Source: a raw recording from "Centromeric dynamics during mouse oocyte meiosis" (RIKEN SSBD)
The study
The dataset holds confocal time-lapses of mouse oocytes in meiosis, on SUMO, PIAS ligases, Sgo2 and PP2A at centromeres, and on centromeric cohesion.

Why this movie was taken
It is one of several recordings of oocytes expressing mEGFP-PIAS1, a SUMO ligase fused to a green fluorescent protein; others in the set use its dominant-negative C350S form, probably for comparison. One oocyte is followed here. Left panel: fluorescence, mEGFP-PIAS1 in green and H2B-mCherry (chromosomes) in magenta, a maximum projection of 10 planes 2.7 µm apart, so depth is lost and overlap in the image need not mean contact. Right panel: transmitted light, middle plane only. Field 30 µm, 0.094 µm per pixel; 105 frames about 9.46 min apart, 0 to 983.4 min. The stage at the first frame is not recorded, and no stimulus time is given. Images are smoothed, gamma 0.8, with fixed contrast per channel for this movie, so a weak channel may show mostly background. Bleaching is uncorrected. Three frames are missing and black; whole-field jumps are probably microscope re-centring.
Question the movie was meant to answer (inferred): where is mEGFP-PIAS1 relative to the chromosomes, and does this change over the recording?

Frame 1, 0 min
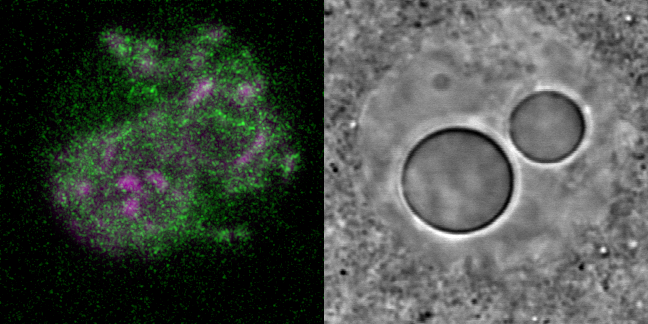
This oocyte is still in prophase I arrest: its nucleus, the germinal vesicle, is intact. In transmitted light, smooth nucleoplasm excludes the granular cytoplasm and holds two dense nucleoli, about 10 and 7 µm across. In mouse oocytes, high cAMP keeps CDK1 inactive at this stage. When the arrest lifts, CDK1 breaks down the nuclear envelope, the chromosomes condense, and a spindle captures the bivalents, whose arms and centromeres are held together by cohesin. Sgo2 and PP2A protect centromeric cohesin through anaphase I. PIAS1 helps transfer SUMO onto target proteins, which can change their binding partners and location; the recording follows where this ligase sits as the chromosomes are remodelled.

H2B-mCherry shows chromatin that is not yet resolved into bivalents: diffuse patches and strands spread through the nucleus, with dense clumps over the larger nucleolus, probably clustered pericentromeric heterochromatin on its surface. mEGFP-PIAS1 is concentrated in the nucleus but does not fill it evenly: it follows the extended chromatin, and nucleoplasm with little H2B carries only about a quarter of the signal. This suggests that much of the ligase is bound to chromatin. It rises little at the densest clumps, so relative to H2B it is weak there, and it is not evidently centromere-restricted. Projection prevents overlap from proving binding.

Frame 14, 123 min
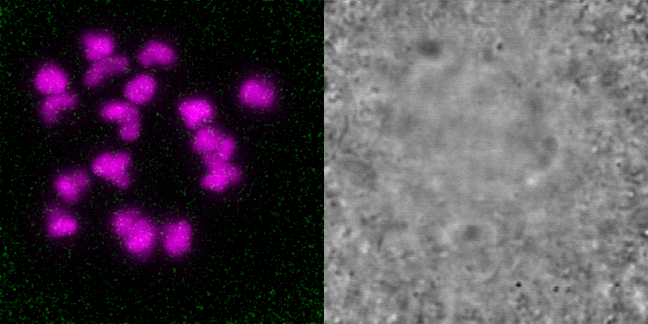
The oocyte has resumed meiosis and moved into prometaphase I, so at 0 min it was probably already leaving arrest. Nuclear mEGFP-PIAS1 is still strong at 28 min, then falls by about 95% in a single interval, to near background at 38 min, as H2B-mCherry resolves into threads around the nucleolus. Abrupt loss as condensation begins fits the nuclear envelope becoming permeable, though a nuclear outline remains. The ligase probably leaked into the cytoplasm: a nucleus about 24 µm wide in a typical mouse oocyte of 75–80 µm would dilute roughly thirtyfold. Degradation could contribute.

By 57 min both nucleoli have gone from the imaged plane, and the chromosomes have gathered into one compact mass. CDK1 activity probably drives nucleolar disassembly and, with condensin, chromosome compaction. By 85 min the chromosomes are short, separate bodies, most likely bivalents, which then spread apart within an organelle-poor zone, with a central gap by 123 min. Growing microtubules probably push them outward, but the spindle is unlabelled.

Diffuse mEGFP-PIAS1 begins to climb again from about 95 min, so new ligase is probably being made. It is marginally higher over bivalents than beside them, too weakly to separate binding from leakage out of the H2B channel.

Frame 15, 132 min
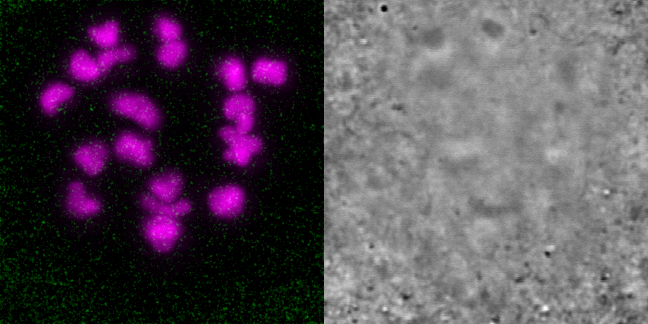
The bivalents are still being rearranged in prometaphase I and have not congressed to a metaphase plate. H2B-mCherry shows them scattered around a chromosome-poor centre that is slightly wider on one side, where a chain of bivalents has straightened and the formerly isolated bivalent now lies beside its end. At the lower edge, a single bivalent stands farther from its neighbouring cluster. These changes in spacing cannot come from stage drift alone, although tumbling of the whole group in projection could account for some of them.

In other mouse oocyte studies, bivalents travel over the surface of a spherical spindle to the rim of its future equator and form a belt before they are stretched and aligned [PMC12457643]. This arrangement would fit, with microtubule growth and chromosome-arm motors probably driving it, but neither is labelled.

mEGFP-PIAS1 remains very faint, slightly denser in the surrounding cytoplasm than in the organelle-poor zone, as expected of a diluted cytoplasmic pool. Any excess over bivalents is too weak to tell from channel leakage.

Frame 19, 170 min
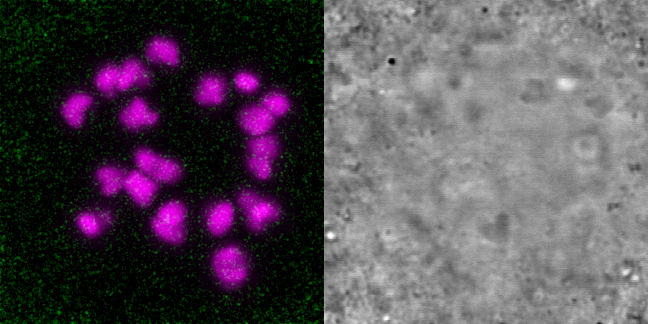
The oocyte is still in prometaphase I: its bivalents keep changing places around a chromosome-poor centre without forming a plate. H2B-mCherry shows the lower cluster coming apart by 151 min, and its lowest bivalent then stands farther outside the group. On one flank, a bivalent from the upper cluster lies farther inward by 161 min, and by 170 min a wide gap separates it from the two-lobed bivalent below, which now sits against its lower neighbours. Such neighbour exchange suggests individually moved chromosomes, probably through changing microtubule contacts, though rotation in depth could contribute. The two-lobed outline could be homologues pulled apart around a chiasma, but a turned or overlapping bivalent would look similar, so it does not establish biorientation.

The oocyte is refilling with mEGFP-PIAS1: its diffuse signal rises by more than half between 132 and 170 min while H2B stays steady. A steady rise fits new synthesis better than constant autofluorescence. The signal remains denser over granular cytoplasm even after the oocyte shifts in the field, so this pattern belongs to the cell. A slight excess over the bivalents could be weak binding or channel leakage.

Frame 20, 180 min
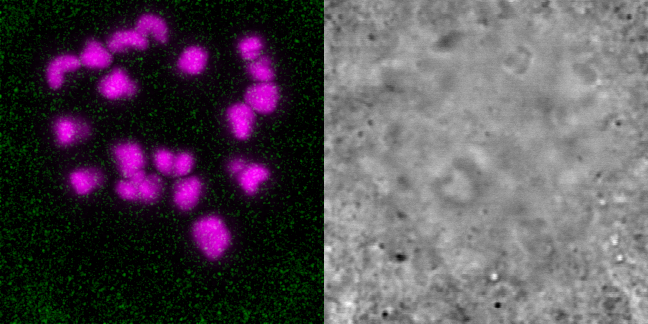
The bivalents are still redistributing in prometaphase I, and the ring they form has opened further instead of collapsing into a plate. H2B-mCherry shows the clusters on one flank separating: the space between the upper and lower groups widens by about 2 µm. The lower cluster also reorganises, with one bivalent apparently leaving it for the outer flank, while a two-lobed body now lies beside its inner lower neighbours. Much of the opposite side keeps its spacing, including the outlying lowest bivalent, so whole-field drift cannot explain the change. Individual moves of roughly 3–4 µm are likely, although identities are uncertain across 9.5 min and rotation in depth could contribute.

Microtubule growth and chromosome-arm motors are probably still pushing bivalents outward, with kinetochore attachments unstable, as in other mouse oocytes at this stage; neither is labelled here. mEGFP-PIAS1 is only about 1.4 times as strong over bivalents as beside them, a difference too small to separate binding from leakage of the H2B channel, so clear recruitment does not accompany this rearrangement.

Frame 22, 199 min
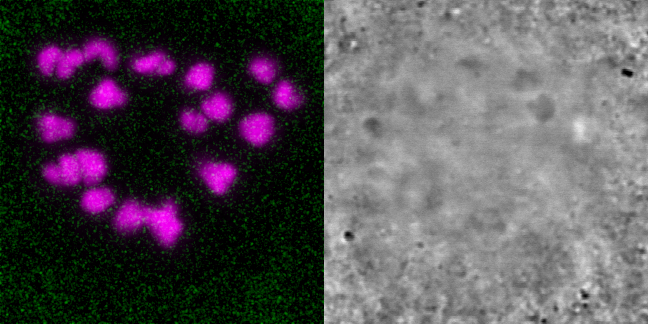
The oocyte is still in prometaphase I, and its bivalents have sorted into a more open ring instead of congressing to a plate. H2B-mCherry shows the lower bivalents drawing together by 189 min, then lying by 199 min in an outward-bowed arc, so the clear centre is about 3 µm deeper. The outlying lowest bivalent now abuts its neighbour in projection. On the opposite flank the chain breaks up: an elongated body leaves it by 189 min, and two bodies lie there at 199 min. These are more likely overlapping bivalents moving apart than separating homologues, which would be premature here.

Some opposing shifts suggest partial rotation, but the unequal spacing changes require local movement too. Sliding along the surface of a microtubule ball into a belt would fit, although no spindle is visible.

The diffuse mEGFP-PIAS1 pool keeps rising, by roughly a quarter since 180 min, without gathering in the cleared centre or on any spindle-like structure. Its slight excess over bivalents has not grown, so there is no clear sign of recruitment.

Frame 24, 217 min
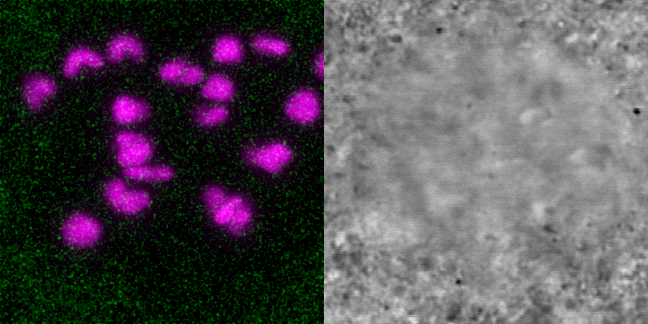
The bivalents remain in prometaphase I and are dispersing further, so the open ring seen at 199 min was not a step settling steadily into a belt. H2B-mCherry shows its lower arc breaking apart by 208 min. By 217 min the two sides of the gap are roughly 5 µm farther apart, and one bivalent stands alone on the outer lower flank. Other bivalents line up in a column well inside that flank, while the overlapping pair above appears to separate. The group now spans at least 30 µm, up from about 25 µm, with one bivalent reaching the edge of the field; these opposing moves exclude drift alone, though turning in depth could add to them.

Continued microtubule growth, with attachments still being made and lost, would probably explain this, but neither is labelled. A slender bar-shaped bivalent and arched ones near the upper edge could be under tension or simply seen from another angle.

mEGFP-PIAS1 is about 1.4 times as strong over the bivalents as beside them, even on isolated ones, but this weak excess could be leakage from the H2B channel and shows no local focus.

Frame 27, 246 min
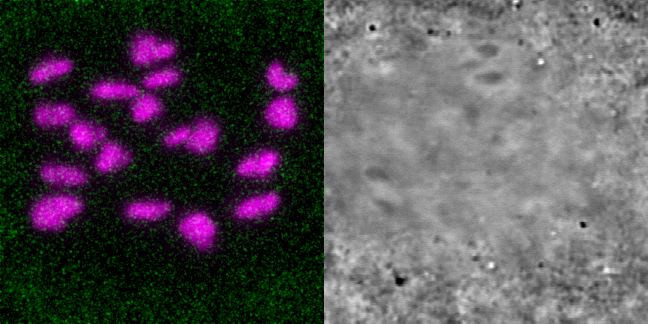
The bivalents are still in prometaphase I, but more of them now share an orientation, an early hint that the spindle is becoming bipolar. H2B-mCherry shows an arched bivalent leaving the inner column's lower end by 227 min and probably becoming the straight bar, about 4 µm long, alone at the lower edge by 236 min. By 246 min many bivalents are elongated roughly parallel, across the field. In other mouse oocytes, kinetochores pulled toward opposite poles stretch bivalents along the spindle axis while chiasmata and arm cohesion hold the homologues together. That is probably starting here, but with poles and kinetochores unlabelled, rotation remains an alternative.

There is no plate: the inner column has spread into a diagonal, and a lower compound body has resolved into two well-separated bodies, supporting overlapping bivalents. The dispersal peaks at 227 min, when the group spans at least 32 µm and runs past the field edge, then reverses to about 28 µm by 246 min.

The diffuse mEGFP-PIAS1 pool continues to rise, with no more than a slight excess on bivalents, stretched or not.

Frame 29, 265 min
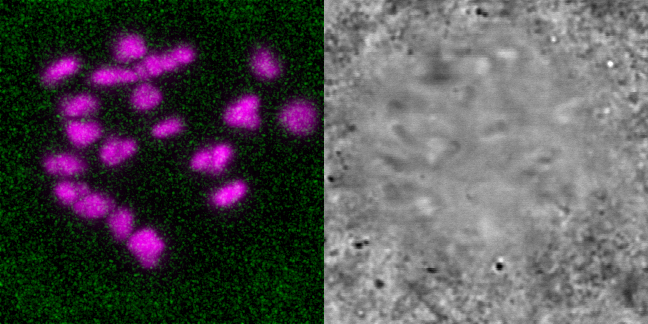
The bivalents are still in prometaphase I, moving separately and not settling onto a common spindle axis, so the 246 min hint of bipolarity is only partly supported. H2B-mCherry shows several central and far-flank bivalents still sharing a slant, but the straight bar at the lower edge probably turned steeply and looks shorter by 265 min, as if tilted in depth or no longer stretched.

The central overlapping pair has parted steadily, from about 2 to 7 µm; its larger member moves outward while two elongated bivalents below it on that flank move inward by roughly 3–4 µm. Meanwhile a broad lower body resolves into two, and the lowest bivalent moves about 5 µm to join them in an arc. Such opposing moves exclude drift alone and suggest provisional microtubule attachments, probably still being corrected, though rotation may contribute. The group contracts slightly, from about 28 to 26 µm, with no plate.

mEGFP-PIAS1 is densest in the surrounding cytoplasm, about half as strong again as in the organelle-poor zone, and its slight excess over bivalents has not increased.

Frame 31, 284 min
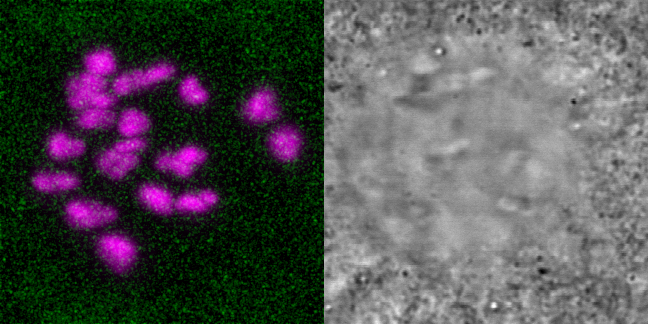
The oocyte is still in prometaphase I, but most bivalents are now moving into the formerly chromosome-poor centre, reversing the earlier spread. H2B-mCherry shows three far-flank bivalents moving inward in both steps, closing on the opposite side by roughly 3–6 µm. One bivalent probably leaves the lower arc and crosses the other way, ending beside the lowest of these three; the gap between them shrinks from about 10 to 4 µm. Two outermost bivalents lag behind, separated from the main group. Bivalents overlap more along the near flank, so some of the gathering may be projection.

Rotation could produce opposing shifts at different depths, but persistent, unequal moves suggest individual transport, probably by kinetochore capture and microtubule motors. This could be early congression, though several bivalents merely share a slant and no plate exists. One lower bivalent lengthens to nearly 5 µm, then shortens, so any tension there is not sustained.

mEGFP-PIAS1 keeps only a slight excess over bivalents, about 1.4 times the adjacent zone, too weak to call recruitment.

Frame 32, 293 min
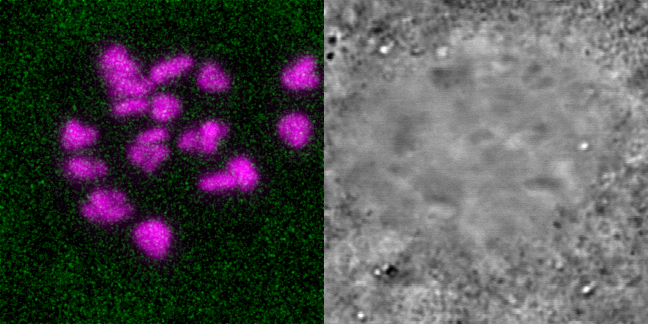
The oocyte is still in prometaphase I, and the inward gathering seen at 284 min has not continued, so it was not yet steady congression. Most H2B-mCherry-labelled bivalents share a displacement of about 2–3 µm, probably drift, but some move differently. The two lower central bodies shift about 3 µm outward relative to neighbours, opening the gap to the paired body at the centre from roughly 5 to 7 µm and drawing closer together in projection. Which is which is uncertain, as the two may have exchanged places.

The two outermost bivalents also separate from each other by about 1 µm, one moving inward and the other not. Such reversals fit provisional attachments that form and fail, though neither microtubules nor kinetochores are labelled and turning in depth could contribute. A lower bivalent looks broader and more lobed, probably through a changed viewing angle. No plate or shared axis has formed.

The slight mEGFP-PIAS1 excess over bivalents does not change through this reshuffling, so clear recruitment is still absent.

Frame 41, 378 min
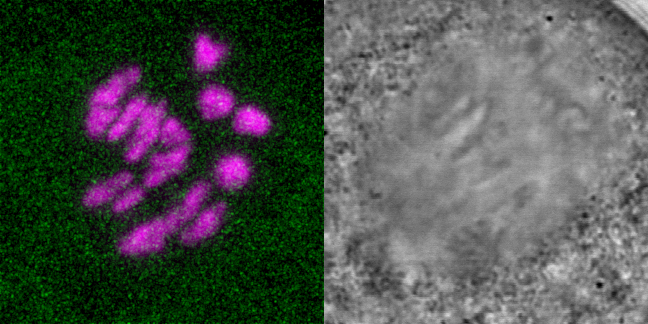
The oocyte has built a clearly bipolar axis and is in late prometaphase I, with most bivalents stretched and congressing. H2B-mCherry shows a few slanted bivalents at 321 min, a shared slant through the lower group by 340 min, and a staggered band of parallel, elongated bivalents by 378 min, arrayed roughly across that axis. One lower central bivalent probably lengthens from about 4 to 6 µm between 303 and 340 min and stays extended at 359 min. Homologous kinetochores are probably being pulled toward opposite poles while chiasmata and arm cohesion resist. Parallel streaks in transmitted light coincide partly with stretched bivalents, so they need not be microtubules.

Congression is incomplete: four compact bivalents lie off the band toward one end of the axis, probably mono-oriented or still unstably attached, though end-on viewing could shorten them. This sustained alignment strengthens the bipolarity suggested at 246 min.

By 378 min the oocyte edge enters the field, about 18 µm from the bivalents. Mouse oocyte spindles relocate to the cortex before anaphase I [PMC6168559], so this is probably migration, though a rolling oocyte could look similar. Diffuse mEGFP-PIAS1 rises about 1.7-fold from 293 min; over bivalents it is only 1.2 times the adjacent zone.

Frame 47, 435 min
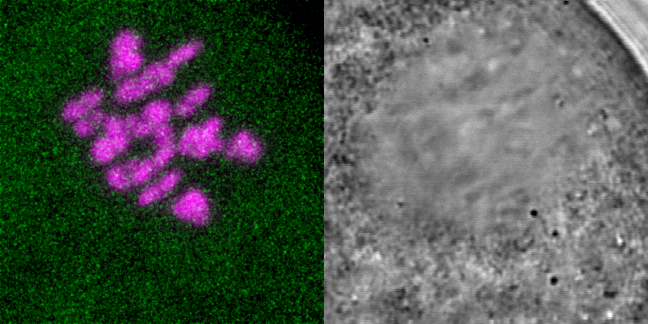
The oocyte is still in late prometaphase I, but the stragglers are congressing toward the band on a sustained bipolar axis. Of the four compact H2B-mCherry bodies off one side at 378 min, the lowest reaches the band's lower end by 407 min and stays beside that group. The two uppermost come closer together and nearer the band, overlapping in projection by 435 min. The fourth lags, moving outward at 397 min and still standing alone. Chromosome-arm motors and kinetochore transport along microtubules probably drive this.

The band opens into upper and lower groups, then closes from 426 min. The elongated bivalents' shared slant flattens by 407 min and later steepens again, suggesting that the spindle rocks or the oocyte turns. One central bivalent lies across the axis from about 397 to 426 min, so it is probably not yet bioriented, though oblique viewing could mislead. The chromosomes now lie about 15 µm from the oocyte edge, nearer than at 378 min.

No tight plate or homologue separation is visible. mEGFP-PIAS1 is about 1.4 times as strong over bivalents as beside them at 435 min, up from 1.2 at 378 min. With H2B brightness steady, leakage would not explain this gain, so a weak association is probably beginning.

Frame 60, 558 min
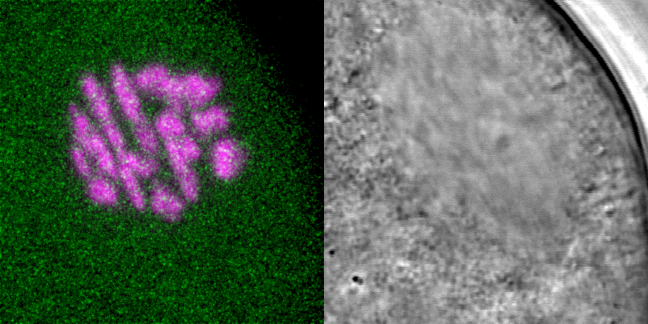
MEGFP-PIAS1 is now accumulating on the chromosomes. Its chromosome-shaped signal is recognisable at 454 min and clear by 482–501 min, when almost every bivalent stands out at about 1.5–1.6 times the adjacent cytoplasm. The cytoplasmic pool rises too, but the excess on chromosomes at least doubles while H2B-mCherry stays steady, so neither dilution nor channel leakage explains it. The signal covers whole bivalents rather than evident centromere dots. New binding sites, phosphorylation or rising dose could each be responsible.

The spindle axis has probably swung through depth, turning nearly end-on to us and then tilting out in another direction, while the oocyte stays in late prometaphase or early metaphase I. From 454 to 492 min almost all H2B bodies look short and rounded, about 20 in number, matching the mouse bivalent count. From 520 to 558 min they appear elongated again on a new shared slant, roughly perpendicular to that at 435 min, and transmitted-light streaks take up the new direction. Temporary tension loss could shorten bivalents, but such coordinated change favours reorientation of the spindle or whole oocyte. It also makes compact shape weak evidence for mono-orientation at 378 min.

The longest bars at 558 min, up to about 13 µm, are probably bivalents overlapping end to end. One compact body stays outside, no edge-on plate is visible, and nothing indicates homologue separation.

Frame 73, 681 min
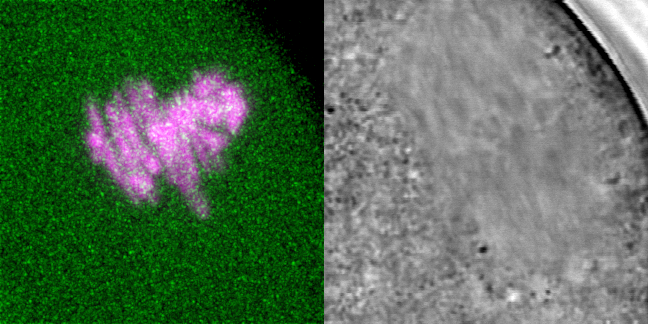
The bivalents are gathering more tightly across a bipolar axis, approaching a metaphase I arrangement, while the spindle or oocyte keeps turning. H2B-mCherry bodies stretched at 558 min look shorter and more broken up at 596–605 min, but slanted streaks are back by 615 min, on a changed slant. This supports the reorientation proposed earlier. Transmitted light later shows fine streaks along the same slant in an organelle-poor zone lying roughly parallel to the nearby cortex, consistent with a spindle near the image plane.

The compact outlier probably joins its neighbours by 624 min, and the central gaps close by 681 min. Rotation probably adds overlap, and the group remains broad with one bivalent end projecting, so a tight plate is not proven. No two sets of homologues part. Still lacking anaphase more than ten hours after nuclear breakdown is late compared with many mouse oocytes; a persistent spindle checkpoint is possible.

mEGFP-PIAS1 continues to build up on the chromosomes, from about 1.5 to 1.7 times the adjacent cytoplasm, while that cytoplasmic pool rises by about a third. The signal follows the stretched bivalents, separate bars being recognisable at 615 min, so it is association with chromosomes along their length. No centromere-like foci stand out.

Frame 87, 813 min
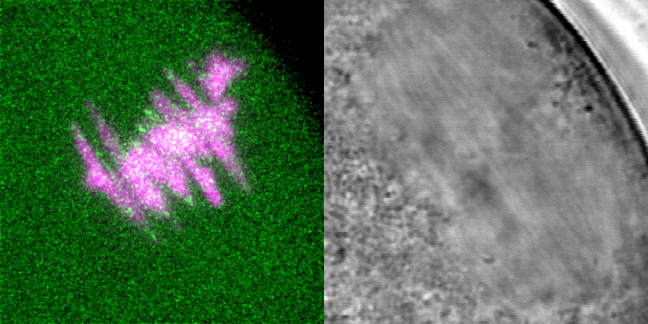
The oocyte has probably reached metaphase I, with bivalents under sustained tension on a bipolar spindle but still no anaphase about 13 h after nuclear breakdown. H2B-mCherry shows the broad group narrowing into an oblique plate by 747 min; tapered ends then project from both faces and remain through 813 min. Kinetochores are probably pulling toward opposite poles while cohesin and chiasmata hold homologues together. The longest streaks may contain overlapping bivalents. The plate turns, and streaks in the organelle-poor zone follow, so the whole spindle is probably rotating. A cluster at the cortical end stands out by 813 min and may be poorly aligned or tilted in depth.

mEGFP-PIAS1 now covers the whole plate at about 1.75 times the adjacent cytoplasm, with both pools levelling off. On top of this coat, small foci and short strands form near several poleward edges, recurring from 747 min. Mouse chromosomes are telocentric, so these bivalent ends are where centromeres are expected, but without a centromere marker a centromeric pool is only probable. Other tips lack a clear focus, and some specks lie over the chromosome mass, so the foci are a minor addition to signal along the chromosomes.

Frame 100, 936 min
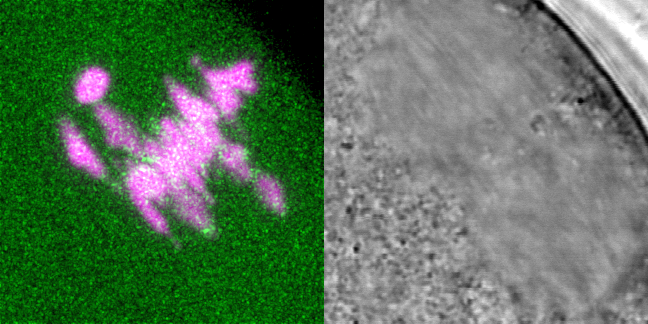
The oocyte is losing its ordered metaphase I plate about 15 h after nuclear breakdown, but without coordinated anaphase. H2B-mCherry shows a mostly stable row of tapered bivalents through 870 min. A broad body at the plate's inner end thickens by 898 min. By 936 min, a compact, round body about 3–4 µm across lies toward one pole, where none was visible at 917 min. It may have come from that inner cluster, which is now slender, and its roundness fits lost bipolar tension or an end-on view.

Toward the opposite pole, an elongated body at 917 min is probably replaced by two separated pieces. Local cohesion failure under prolonged pulling could separate homologues, but overlapping bivalents moving apart, or a failed attachment, would look similar. Most chromatin stays central and spindle streaks persist.

mEGFP-PIAS1 still coats the chromosomes, at about 1.6–1.7 times the adjacent cytoplasm, and the round body carries it too. Brighter foci recur, some at poleward tips, others between bivalents or at inner ends. This weakens the earlier centromere-like pattern, so recruitment specifically to centromeres remains uncertain.

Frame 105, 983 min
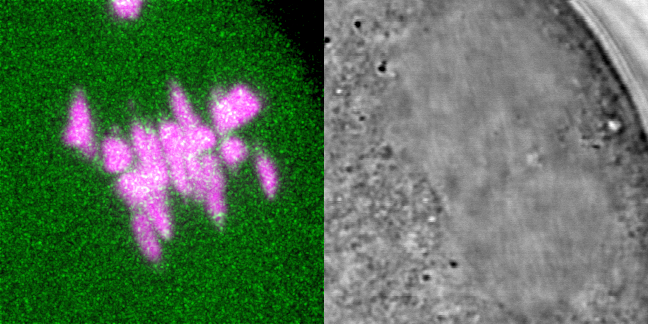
The oocyte ends the recording without anaphase, nearly 16 h after nuclear breakdown, and one chromosome body has been carried farther poleward. The compact H2B-mCherry body moves from about 6 to 12 µm from the nearest elongated bivalent, mostly between 946 and 964 min, while the others remain near the plate; by 974 min it is partly outside the field. Such one-sided transport fits a mono-oriented bivalent or a prematurely freed homologue or chromatid; no partner clearly moves oppositely. Spindle streaks and bivalents turn together, but in-plane rotation would not change that distance.

By 974–983 min the row loosens, with compact bodies beside stretched bivalents, suggesting uneven tension or tilt. The outermost piece on the opposite side lies beside the plate, parallel to the spindle axis, so it is more likely a stretched bivalent than a separated homologue. Persistent attachment errors may sustain checkpoint signalling, which is not measured here.

mEGFP-PIAS1 remains on the chromosomes at about 1.6 times the adjacent cytoplasm, slightly less than at 813 min. The displaced body carries it at a similar level, roughly 1.4–1.6 times, so the ligase stays on a chromosome that has left the plate. Foci are sparse, at a few tips, and centromeric placement remains unproven.

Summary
This oocyte left prophase I arrest but did not divide. In meiosis I, nuclear breakdown exposes condensing bivalents to microtubules. Cohesin holds homologues together while opposite poles pull on them, until the checkpoint permits separase to act.

At 0 min the nucleus was intact, with mEGFP-PIAS1 following its chromatin. Between 28 and 38 min that pool dispersed as chromatin condensed, and both nucleoli had gone by 57 min. By 85 min separate bivalents were visible. They spread around an empty centre, reaching at least 32 µm across at 227 min, and exchanged neighbours until about 300 min, probably through short-lived microtubule attachments. Parallel stretching established a bipolar axis by 340–378 min as the chromosomes came nearer the oocyte edge, and the axis later changed direction repeatedly, as if the spindle or oocyte turned. A plate-like row with tapered bivalent ends formed by 747–813 min. It loosened from about 898 min, and one compact body moved poleward, reaching about 12 µm from its nearest elongated neighbour. No anaphase followed by 983 min, nearly 16 h after nuclear breakdown.

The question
The movie largely answers the question. mEGFP-PIAS1 overlaps extended chromatin in the intact nucleus, disperses by 38 min, and returns to the chromosomes. Through prometaphase it is only about 1.2–1.5 times as strong over bivalents as beside them, too little to separate binding from channel leakage. From 454 min bivalent-shaped signal is recognisable, and it is clear by 482–501 min. It peaks near 1.8 times the adjacent cytoplasm at 740–830 min and is still about 1.6 at 983 min, including on the displaced body. H2B brightness hardly changes while this signal first appears, between 454 and 530 min, so leakage does not explain its onset.

Late association along chromosomes is therefore well supported. Centromeric placement is unproven: small foci recur near some poleward ends from 747 min, but others lie between bivalents or at inner ends, many tips lack them, no centromere marker is present, and projection merges depths.

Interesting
1. The diffuse mEGFP-PIAS1 pool climbs steadily from about 95 min and levels off after about 750 min, so synthesis probably continues. The chromosome-to-cytoplasm ratio also rises, from about 1.2 at 378 min to nearly 1.8, so binding grows faster than the pool. Two C350S oocytes from the set show no such enrichment up to about 330 min, and their fusion fills the nucleus at the start. Chromosome binding may therefore need the intact ligase. Confidence is moderate: expression and display scaling differ between movies. In C. elegans oocytes a PIAS ligase acts in a ring complex between homologues [PMC5222697]. Titrate dose, add a centromere marker, and tag endogenous PIAS1.

2. One compact body leaves the plate after 917 min, with no partner clearly moving oppositely. It could be a mono-oriented bivalent, or a homologue or chromatid freed by cohesion failure. The movement is secure, its identity is not. Track kinetochores in 3D, stain for REC8, and count chromosomes in spreads.

3. Stretched bivalents persist for hours without anaphase. Two other wild-type PIAS1 oocytes in the set also remain undivided at the end, while a third and two C350S oocytes divide by about 540 min. Excess active PIAS1 could delay anaphase, but checkpoint arrest or imaging stress could too, and five other oocytes are few. Compare matched doses with uninjected oocytes, follow securin and MAD2, and add an MPS1 inhibitor.

